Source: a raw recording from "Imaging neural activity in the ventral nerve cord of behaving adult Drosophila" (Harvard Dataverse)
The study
The authors open the dorsal thorax of adult flies so that nerve cord neurons and neck-connective axons can be imaged by two-photon microscopy while the legs move on a spherical treadmill.

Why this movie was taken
It is one whole trial of many, collected to learn when Moonwalker Ascending Neurons (MANs), which run from nerve cord to brain, are active; earlier work had only activated them artificially. Adult female, MAN>GCaMP6s; tdTomato. Left: x-z cross-section of the neck connective, depth vertical, 0.104 µm/px horizontally. Cyan is GCaMP6s (calcium), red is tdTomato (activity-independent), white is both. The line labels a dorsal and a ventral pair; individual spots and the fly's left/right are not identified. Shifts or changes shared by both colours suggest tissue motion, which is uncorrected. Right: infrared side view, one snapshot per frame, with computed yellow tint on moving pixels; black where video is missing (it covers 0.8-245.4 s). 300 frames, 0.821 s apart, each a smoothed mean of 2 scans; steps and walking direction are not resolved. No air puff was detected.

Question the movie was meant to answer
Does calcium in these axons change over the trial, in which spots, and does any change relate to what the fly is doing?

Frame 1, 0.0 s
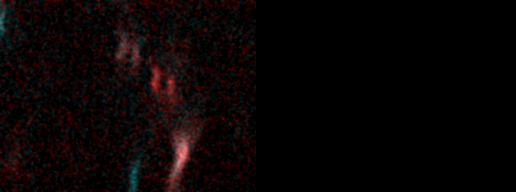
Moonwalker Ascending Neurons carry information from the ventral nerve cord, where leg circuits lie, up through the neck connective to the brain. In earlier work, artificially activating the moonwalker descending neurons made flies walk backward (PMC7710706), and activating MANs regulated behavioural persistence (PMC10076225); neither shows when MANs fire naturally. Spikes travelling along an axon open voltage-gated calcium channels. GCaMP6s brightens as it binds this calcium and fades over a second or more, so it reports bursts rather than single spikes. TdTomato fills the same axons regardless of activity, so a rise in GCaMP6s alone would indicate calcium, while a change in both would suggest movement.

At the start, a profile in the middle of the connective is dominated by tdTomato with little GCaMP6s, consistent with axons at low calcium, though expression level and display scaling also set this balance. It appears as two closely spaced copies, and so does the fainter patch on one side of it, which probably reflects tissue shifting between averaged scans rather than paired axons. The patch and a brighter, elongated structure on the other side carry both signals, which one frame cannot read as activity. Two streaks with almost no tdTomato are probably not MAN axons; autofluorescent tissue is a possible source. Behaviour video has not begun, so what the fly is doing is unknown, and this frame serves only as a provisional baseline.

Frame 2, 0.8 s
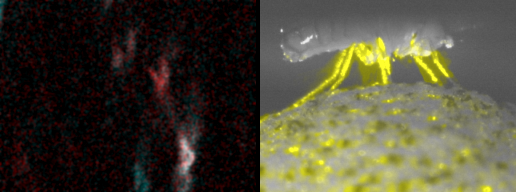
The fly is already active as behaviour video begins: its legs and the ball surface beneath them are both flagged as moving, so the legs are probably turning the ball in a bout of walking. One snapshot gives neither direction nor step pattern, and when the bout began is unknown.

Inside the neck, the connective shifts and deforms. The doubled middle profile changes from parallel strips to a converging V, the patch beside it is reshaped, and the lower structure and its neighbouring tdTomato-poor streak are also displaced. Because both fluorophores follow these changes, tissue motion is the best explanation, probably from the body's effort during leg movement.

The lower structure also looks whiter: its GCaMP6s-to-tdTomato ratio nearly doubles. That could be calcium entering a spiking MAN axon, but the motion may have brought different tissue into the imaging plane. The patch and middle profile gain much less and the middle profile remains tdTomato-dominated, so no clear calcium rise accompanies the movement there.

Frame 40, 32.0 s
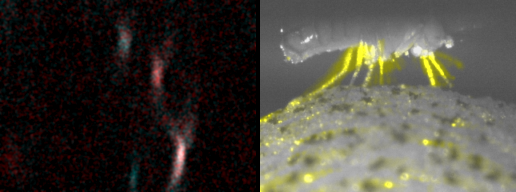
MAN calcium surges inside the first bout, drains, and surges again in a later one, while a bout between them brings no surge. By 2.5-3.3 s, with the legs still turning the ball, the GCaMP6s-to-tdTomato ratio has risen about fourfold in the patch and middle profile since 0.8 s; the lower structure is also high. From the stop at 4.1 s all three drain, so the excess still visible at 5.7 s is leftover calcium. A second bout, 7.4-10.7 s, only slows the decline in the patch and middle profile, and by 16.4 s, at rest, all three are tdTomato-dominated.

The axons then respond with different timing to walking that starts at 18.1 s. The lower structure gains GCaMP6s from about 19 s, whereas the patch and middle profile start up at 20.5 s, as the abdomen tip moves, and jump together at 21.3 s. The tdTomato-poor streak does not brighten with the jump, so motion alone explains it poorly.

By 32.0 s the patch and middle profile have lost more than half of the peak although walking has continued, while the lower structure has stayed raised. The first two probably fire in bursts within bouts; the third may follow walking itself.

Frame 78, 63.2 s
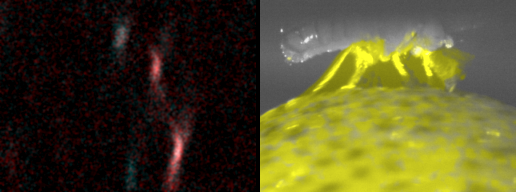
The patch and middle axons fire two bursts during walking, and the lower structure keeps its own time. At 36.9 s the fly is still and all three are tdTomato-dominated. Walking resumes at 38.6 s; the patch and middle profile begin to gain GCaMP6s at 41.0 s and jump about sixfold over rest by 43.5-44.3 s, just as the abdomen tip moves and the tissue shifts. The lower structure only about doubles. The fly stops at about 46 s, so the high patch and middle profile there and at 47.6 s are leftover calcium, already draining.

In the bout from 50.1 s the order reverses. By 55.0 s the lower structure has more than doubled while the patch and middle profile fall, which argues against one shared signal. All three are high at 58.3 s, after another abdomen movement at 56.6 s. By 63.2 s the ratio has roughly halved in all three although ball motion is extensive, so activity does not simply scale with vigour.

The doubled profiles at 42.7 s, streak included, support tissue shifting between scans. The tdTomato-poor streak also brightens at 58.3 s, making it a weak control there, but it stays faint at 47.6 s.

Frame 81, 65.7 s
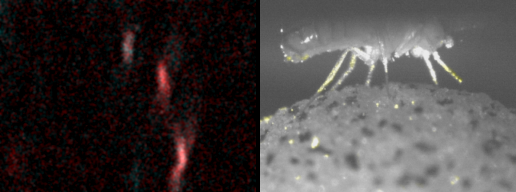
The fly stops walking and MAN calcium keeps draining, with no burst at the stop. Legs and ball are still moving strongly at 64.8 s, but by 65.7 s the ball is nearly still and only slight leg movement remains. The middle profile was already tdTomato-dominated during the walking and stays so. The patch loses its GCaMP6s excess and turns more tdTomato-weighted, while the lower structure gains a little GCaMP6s at 64.0-64.8 s, in keeping with its tendency to rise during walking, and loses it again by the stop.

This differs from the stop near 46 s, when patch and middle profile were still high from a burst just before it, so stopping alone does not reliably raise MAN calcium. Because their ratio fell before the legs stopped, firing probably waned earlier in the bout, with GCaMP6s now releasing leftover calcium.

All three structures shift together in both fluorophores as walking ends, probably as the body relaxes. The tdTomato-poor streak dims too, so some of the GCaMP6s loss may reflect a changed imaging plane.

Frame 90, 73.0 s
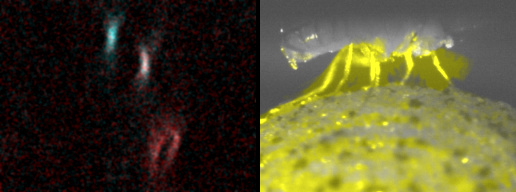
MAN calcium stays low while the fly rests, then jumps in the patch and middle axons as vigorous movement returns. With legs and ball almost still through 71.4 s, all three structures remain tdTomato-dominated, consistent with little firing during rest.

By 72.2 s the legs and ball are moving strongly, the abdomen tip moves and the patch and middle profile look doubled; both have begun to gain GCaMP6s. By 73.0 s the ratio is about five times its resting value in both, leaving the patch strongly GCaMP6s-dominated and the middle profile nearly balanced, so these axons probably fired a burst near movement onset. As in the earlier bursts, a movement of the abdomen and a tissue shift come with the rise, which suggests that the axons respond to a particular whole-body action. Whether firing preceded it cannot be resolved.

The lower structure, also doubled by tissue motion, gains GCaMP6s too but remains tdTomato-dominated. The tdTomato-poor streak does not brighten, so motion alone is a poor explanation. The patch and middle profile have now risen together in every burst, suggesting that these axons share drive.

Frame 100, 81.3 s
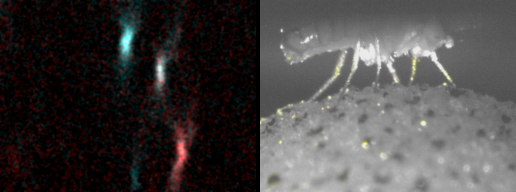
The patch and middle axons hold high calcium through several seconds of walking and then surge further, so firing is not confined to the start of a bout. From 73.0 to 78.0 s the patch ratio slips only about a tenth and the middle profile somewhat more. At rest, calcium in these axons falls by more than half in a few seconds, so continued or repeated spiking probably sustains this plateau. Both climb from 78.8 s and peak at 79.6 s, which suggests a fresh burst.

By 81.3 s the fly is nearly still, but the patch remains strongly GCaMP6s-dominated and the middle profile balanced. As near 46 s, spikes before the stop probably left calcium that is still clearing, though continued firing is possible.

The lower structure follows a different course: it doubles between 74.7 and 77.1 s, while the other two are flat or falling, gains almost nothing in their burst, and is draining by the stop. That fits a response to walking more than to the bursts. At 78.8 s the profiles are doubled as the burst begins, so bursts may accompany a sudden body movement. Motion alone fits poorly, because the tdTomato-poor streak stays faint.

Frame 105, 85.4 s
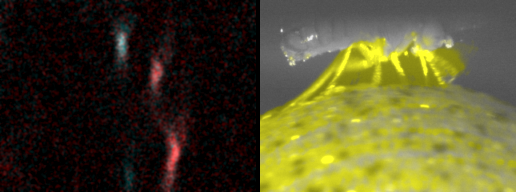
The patch and middle axons clear their calcium while the fly rests, and the next bout begins without an obvious new burst. Between 81.3 and 83.7 s, with the ball still and only slight leg movement, the patch loses much of its GCaMP6s excess and the middle profile goes from balanced to tdTomato-dominated. This gradual fall supports lingering calcium from earlier spikes over strong continued firing during the pause.

Legs and ball are moving vigorously by 84.5 s, yet at 85.4 s the middle profile is still lower and the patch only mildly GCaMP6s-weighted. Movement onset therefore does not reliably recruit these axons within about a second; a delayed or weak response remains possible. The lower structure drains to a low level in the rest and gains a little GCaMP6s at 85.4 s, though it stays tdTomato-dominated.

Tissue shift doubles the patch and middle profile at 84.5 s without a surge by 85.4 s, so displacement of the tissue does not by itself produce a rise. The tdTomato-poor streak fades and then returns at 85.4 s while the middle profile stays low, so a changed imaging plane alone explains the loss poorly.

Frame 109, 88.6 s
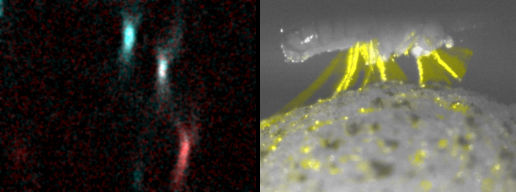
The patch and middle axons fire a delayed burst within the ongoing bout, reaching high calcium more than two seconds after vigorous movement was already under way. At 86.2 s the patch is still only mildly GCaMP6s-weighted, although the doubled middle profile has begun to gain. By 87.0 s, with legs and ball moving strongly and the abdomen tip moving too, the patch is strongly GCaMP6s-dominated and the middle profile balanced. Both peak at 87.8 s and remain high at 88.6 s as ball motion wanes but the legs still move, so spiking probably continued past the first rise, though GCaMP6s's slow decay also prolongs the signal.

The lower structure gains modestly through the bout but stays tdTomato-dominated, again separating it from the two axons that seem to share drive. The tdTomato-poor streak brightens only briefly at 87.0 s and has dimmed while the axons are at their peak, so motion alone explains the surge poorly.

Doubling at 86.2 s comes just before the surge, so a link with sudden body movement remains likely even though the shift at 84.5 s brought no rise.

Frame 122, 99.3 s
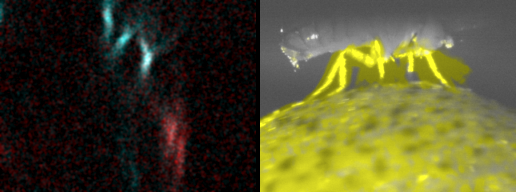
The patch and middle axons clear their calcium through a rest, then fire again and keep climbing through several seconds of vigorous walking. With legs and ball almost still from 90.3 s, the middle profile returns to tdTomato-dominated by 91.9 s and the patch reaches near balance by 93.6 s. This steady decline fits leftover calcium with little new firing.

The fly starts to walk at 94.4 s with its abdomen tip moving strongly, and the profiles split into widely separated copies. At that moment both axons are still low; by 95.2 s the patch ratio has tripled and both copies of each profile carry the extra GCaMP6s, which motion alone would not give them. The abdomen movement and tissue shift thus come with or just ahead of the burst. Slight movement of the legs and abdomen tip at 93.6 s brought no rise, so small movements probably do not recruit these axons. The ratio keeps climbing to 99.3 s, when the middle profile is GCaMP6s-weighted, so continued or repeated spiking is likely.

The lower structure triples from a very low level early in the bout but stays tdTomato-dominated. The tdTomato-poor streak stays faint, supporting a calcium change.

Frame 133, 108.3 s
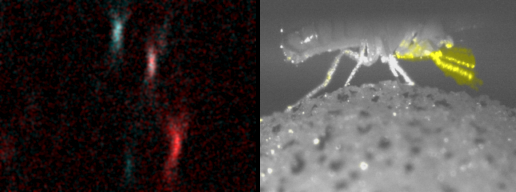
The fly stops walking and switches to what is probably front-leg grooming, while calcium drains from the patch and middle axons. At 101.0 s the ball is nearly still, yet both axons remain strongly GCaMP6s-weighted, so they probably spiked up to around the stop. By 103.4 s the front legs are lifted and moving ahead of the body; at 108.3 s they are held together in front of the head as if rubbing, with the other legs planted. Over these seconds the middle profile returns to tdTomato-dominated and the patch loses about half its ratio, remaining GCaMP6s-weighted, with no new rise.

Sustained front-leg movement therefore does not visibly provoke a burst, which suggests that bursts relate to walking or whole-body effort rather than any leg movement. The fall is slower than in the earlier rests, so weak residual firing during the first seconds of grooming is possible, although a very large calcium load may also clear slowly.

The lower structure gains some GCaMP6s as walking ends at 100-101 s, then loses it by 105.1 s. The tdTomato-poor streak is also stronger at 101.0 s, so a changed imaging plane may contribute.

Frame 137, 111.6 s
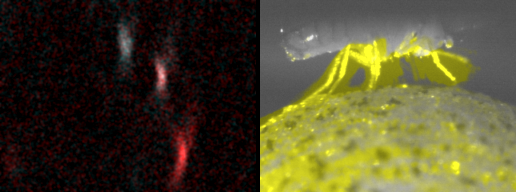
The fly ends its front-leg grooming and starts vigorous movement, probably walking, while the patch and middle axons stay near their low-calcium state. The front legs keep rubbing or sweeping ahead of the head through 110.8 s, when the middle and hind legs also begin to shift; at 111.6 s legs and ball are moving strongly.

The patch goes from GCaMP6s-weighted to nearly balanced and levels off by 110 s, and the middle profile stays tdTomato-weighted, as does the lower structure. This completes the calcium decline through grooming and shows no burst at the switch, as at the 84.5 s onset, though one frame into the bout a delayed response could still follow.

The profiles blur or double at 110.8 s, before strong leg movement is visible, so the body probably shifts posture as grooming ends. The ratios do not rise with this shift, another sign that displacement alone does not mimic a burst.

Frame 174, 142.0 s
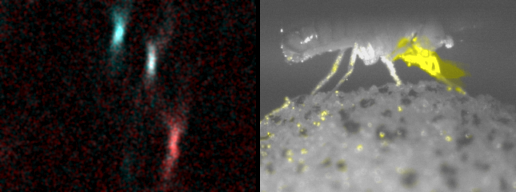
The patch and middle axons fire in three separate bursts, one per walking bout, while the lower structure climbs through each bout on its own schedule. The bout under way at 111.6 s recruits the pair by 112.4 s, within about a second. In the next bout, from 121.5 s, they stay low for nearly five seconds of vigorous walking and jump only at 126.4 s. In the third, from 135.4 s, they jump at 138.7 s, just after a strong movement of the abdomen tip and a tissue shift. Delay from walking onset is therefore very variable; a particular action within the bout is a better candidate trigger than walking effort.

The lower structure rises about fivefold by 115.7 s, and in the second bout it triples by 123.9 s while the other two do not change at all. Its calcium therefore follows walking independently, and falls at each stop. Its tdTomato stays steady, so a plane shift is unlikely to explain the gain.

Calcium drains through the rests at 116.5-120.6 and 128-134.6 s. By 142.0 s the ball is nearly still and only the front legs move strongly, perhaps as grooming begins; the high patch and middle profile are leftover calcium from walking.

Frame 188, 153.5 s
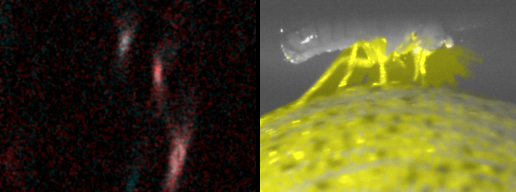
The fly grooms with its front legs for several seconds while the patch and middle axons clear their calcium, then walks again without an evident new burst in them. From 143.6 to 149.4 s the front legs reach, sweep and meet ahead of the head, with the other legs planted and the ball still. The patch falls steadily from GCaMP6s-dominated to below balance, and the middle profile goes from balanced to tdTomato-dominated by 147.7 s, about as fast as during rest. Because calcium drains throughout this sustained movement, the high signal at 142.0 s was probably left from walking; as in the first grooming episode, front-leg movement does not visibly recruit these axons. Nor does a movement of the abdomen tip near 146-147 s, so moving the abdomen is not enough without walking.

Legs and ball move vigorously from 151.0 s, yet both axons remain low at 153.5 s. About 2.5 s of walking has brought no clear response, although earlier bouts allow a late one.

The lower structure does respond: it climbs about threefold between 151.0 and 153.5 s, as in earlier bouts. The tdTomato-poor streak strengthens slightly too, so a changed plane may contribute, but the repeated link with walking favours calcium.

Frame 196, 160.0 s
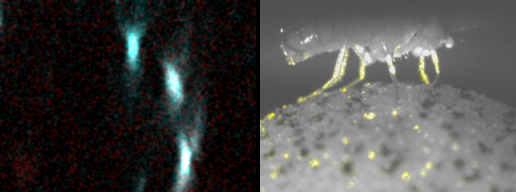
All three MAN structures end in a strong shared calcium surge, the largest joint event so far. The walking bout that had brought no response in the patch and middle axons recruits them late: both are still low during vigorous walking through 155.1 s. The lower structure has by then held a walking-related gain for about two seconds. At 155.9 s, as the ball almost stops but the legs still move, all three jump together, leaving the patch GCaMP6s-dominated and the middle profile balanced.

The ratios hold through renewed walking at 157.6 s, then climb again in all three at 158.4-159.2 s as the abdomen tip moves and the tissue shifts. GCaMP6s dominates in all three by 159.2 s and still does at 160.0 s, when legs and ball are nearly still. Firing probably intensified late in walking, though spiking into the stop is possible.

Tissue motion doubles the profiles at 159.2 s, but each copy carries the raised ratio and the tdTomato-poor streak stays faint, so motion alone fits poorly. The lower structure seems to have two inputs: one that comes with walking, and one shared with the others that showed clearly here.

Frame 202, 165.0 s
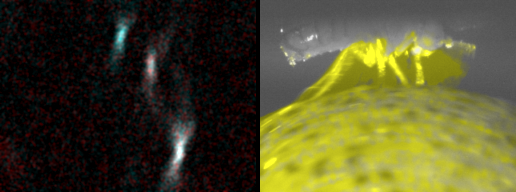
The MAN structures clear the calcium from their shared surge at unequal rates while the fly rests, and the next bout starts without a visible new burst. From 160.9 to 163.3 s the ball is still and the legs move only slightly. The middle profile goes from GCaMP6s-dominated to about balanced, the patch dims but stays GCaMP6s-dominated, and the lower structure loses only about a tenth of its ratio. In earlier rests the lower structure lost half or more of its excess in a similar time, so it probably keeps firing for a while after the fly stops; a saturated peak or a shifted plane could also slow the apparent fall. In the middle profile the decline points to strong spiking that ended around the stop. The patch was tdTomato-dominated in earlier long rests, so its persistent excess is leftover calcium.

Legs and ball move vigorously at 164.1 and 165.0 s, yet none of the three rises clearly above its level in the rest. As at 84.5 and 151.0 s, movement onset alone does not promptly recruit the patch and middle axons, though a late response could follow. Tissue motion doubles the patch and middle profile at 164.1 s and dims them in both fluorophores, so only the ratio is informative there.

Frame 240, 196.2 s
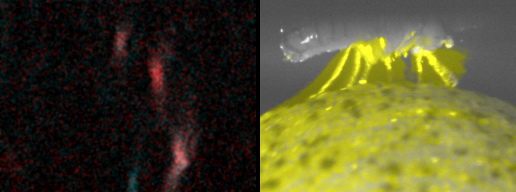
The bout that began without a response recruits the patch and middle axons late, and their calcium then drains to one of its lowest states despite much more walking. By 168.2 s the patch and middle profile have fallen to about half of their 163.3 s level while the lower structure, after a dip, is back at that level during the same walking. At 169.9 s, just after an abdomen movement and tissue shift, the patch and middle profile jump; a second rise peaks at 172.3 s as walking restarts after a brief pause.

The fly then walks with only short breaks to about 187 s, yet GCaMP6s falls steadily in both. Prolonged walking alone therefore does not sustain their firing. The lower structure drops to a low point at 183.0 s and about doubles by 187.1 s as walking continues, again without them. In the full stop at 191.2 s all three are tdTomato-dominated. Walking resumes at 194.5 s; by 196.2 s the lower structure has tripled while the other two have not moved.

The tdTomato-poor streak is strongest near 190 s, in a rest, while all three axons are draining, so it is not a readout of their calcium, although the imaging plane has probably shifted.

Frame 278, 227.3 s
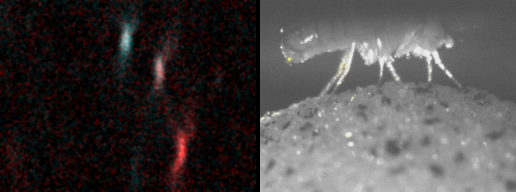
The patch and middle axons fire twice in one long stretch of walking, empty their calcium during a rest, and fire again in the next bout. At 197.0-197.8 s, with the abdomen tip moving and the tissue shifting, GCaMP6s jumps in both and climbs further in the lower structure, a shared event that is still evident at 201.1 s. The pair's ratio then falls by about half by 205.2 s, across a brief pause at 202.7 s, and surges anew from 206.0 s to a peak at 207.6 s.

The lower structure loses GCaMP6s during that second burst, but its tdTomato brightens by nearly half and stays so through the rest. The imaging plane has therefore probably moved along or across this axon, and its low ratio between 206 and 215 s is not good evidence of silence.

As the fly stops at 209.3 s, the middle profile drains faster than the patch; by 216.7 s all three are tdTomato-dominated. Walking resumes at 218.3 s, and the lower structure has more than doubled by 221.6 s while the pair is still low. The pair jumps at 222.4 s, as the abdomen tip moves, and peaks at 223.2-224.1 s. At 227.3 s, in stillness, both are only partly raised: leftover calcium.

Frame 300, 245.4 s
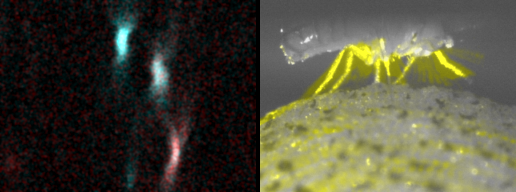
The patch and middle axons stay quiet through a walking bout and a grooming episode, then surge in the next bout. Legs and ball move vigorously from 229.8 to 232.3 s, yet both drift slowly down. The lower structure instead triples by 233.1 s. Because it has climbed in nearly every walking bout, this solitary rise is probably its own walking-related calcium rather than an oddity of the plane; it drains once the ball stops.

From 233.1 to 239.7 s the ball is almost still while the front legs move, reaching ahead of the head at 236.4 s as if grooming. The patch holds roughly level, with at most a slight bump near 237 s, and becomes tdTomato-weighted by 239.7 s; again no burst accompanies front-leg movement.

Walking resumes at 241.3 s. The pair is low at 242.1 and 242.9 s while the lower structure begins to rise. At 243.7-244.6 s the abdomen tip moves strongly and the pair jumps, the patch about fourfold; both remain high at 245.4 s with legs and ball still moving. This fits another delayed burst tied to a body movement. The tdTomato-poor streak also strengthens, so a plane shift may contribute, but probably not to the whole rise.

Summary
MANs carry spikes from leg circuits in the nerve cord to the brain. Spikes admit calcium, which GCaMP6s reports with a slow decay, while tdTomato gives the activity-independent reference. The three MAN-like structures repeatedly filled with calcium and emptied from a low resting GCaMP6s-to-tdTomato ratio.

The patch and middle profile rose and fell almost as one (correlation 0.97), in abrupt bursts at 2.5, 21.3, 43.5, 73.0, 78.8, 87.0, 95.2, 112.4, 126.4, 138.7, 155.9, 169.9, 197.8, 206.0, 222.4 and 243.7 s, with a slower rise near 58 s. Nearly every walking bout contained one, but anywhere from about 1 to 7 s after walking began; two bouts (7.4-10.7 and 229.8-232.3 s) had none. Their calcium then drained, with a time constant of about 3-4 s in most rests.

The lower structure behaved differently. It gained GCaMP6s gradually, at least doubling in 15 of 18 walking bouts, including stretches when the pair was flat or falling (50-55, 121.5-124.7, 151.0-155.1, 229.8-233.1 s). It joined the pair strongly in a few events, above all at 159-160 s.

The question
The movie answers this well for calcium and partly for behaviour. GCaMP6s changes against a fairly steady tdTomato signal in all three structures. Tissue motion and plane shifts limit single readings (the lower structure at 206-215 s, for example), and the brightest peaks are clipped. Motion alone cannot explain the surges: the ratio stays raised after the tissue settles and drains over seconds, and comparable shifts at 84.5, 192.0, 215 and 237.2 s brought no surge.

Rises belong to walking, not to rest or probable front-leg grooming, and high calcium in stillness (46-48, 81.3 s) is mostly left over. For the patch and middle axons, walking is not sufficient; the better predictor is a whole-body event. The abdomen tip moved at, or within one frame before, 20 of 23 rapid rises, against about a third expected for random moments of walking. The movie does not show walking direction, whether firing leads the movement, or which structures are the dorsal or ventral pair.

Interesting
1. *Bursts tied to a body movement.* The variable delay after walking onset, together with the abdomen movement and tissue shift at each burst, suggests that the patch and middle axons respond to a specific action rather than to walking as such. Other recordings of MANs found stronger encoding of pushing on the ball and backward walking than of forward walking (PMC10076225), so pushing or reversal is a good candidate. Confidence is high for the association, low for the action. The 30 fps video with ball velocity and leg tracking, aligned to each burst, would test it.

2. *Two kinds of axon.* The lower structure follows walking more than it follows bursts, so a higher threshold for the same drive cannot explain it. Another fly of the same line has the same arrangement: two upper spots that move together (0.97) and a lower one only loosely tied to them (about 0.46). The upper two are probably one MAN pair and the lower belongs to the other, but this is a guess. Confidence is high that the signals differ. Single-pair driver lines or tracing each axon to its cell body would settle identity.

3. *Front-leg movement without bursts.* Calcium drained or held level through three probable grooming episodes (about 102-111, 142-149 and 233-240 s), although more slowly than in rest in the first and third, so weak firing is not excluded. MANs may distinguish walking from grooming, or receive little front-leg input. Confidence is moderate that strong bursts were absent, low for the cause. Evoking grooming from a calcium baseline, and imaging during passive movement of single legs, would test both.

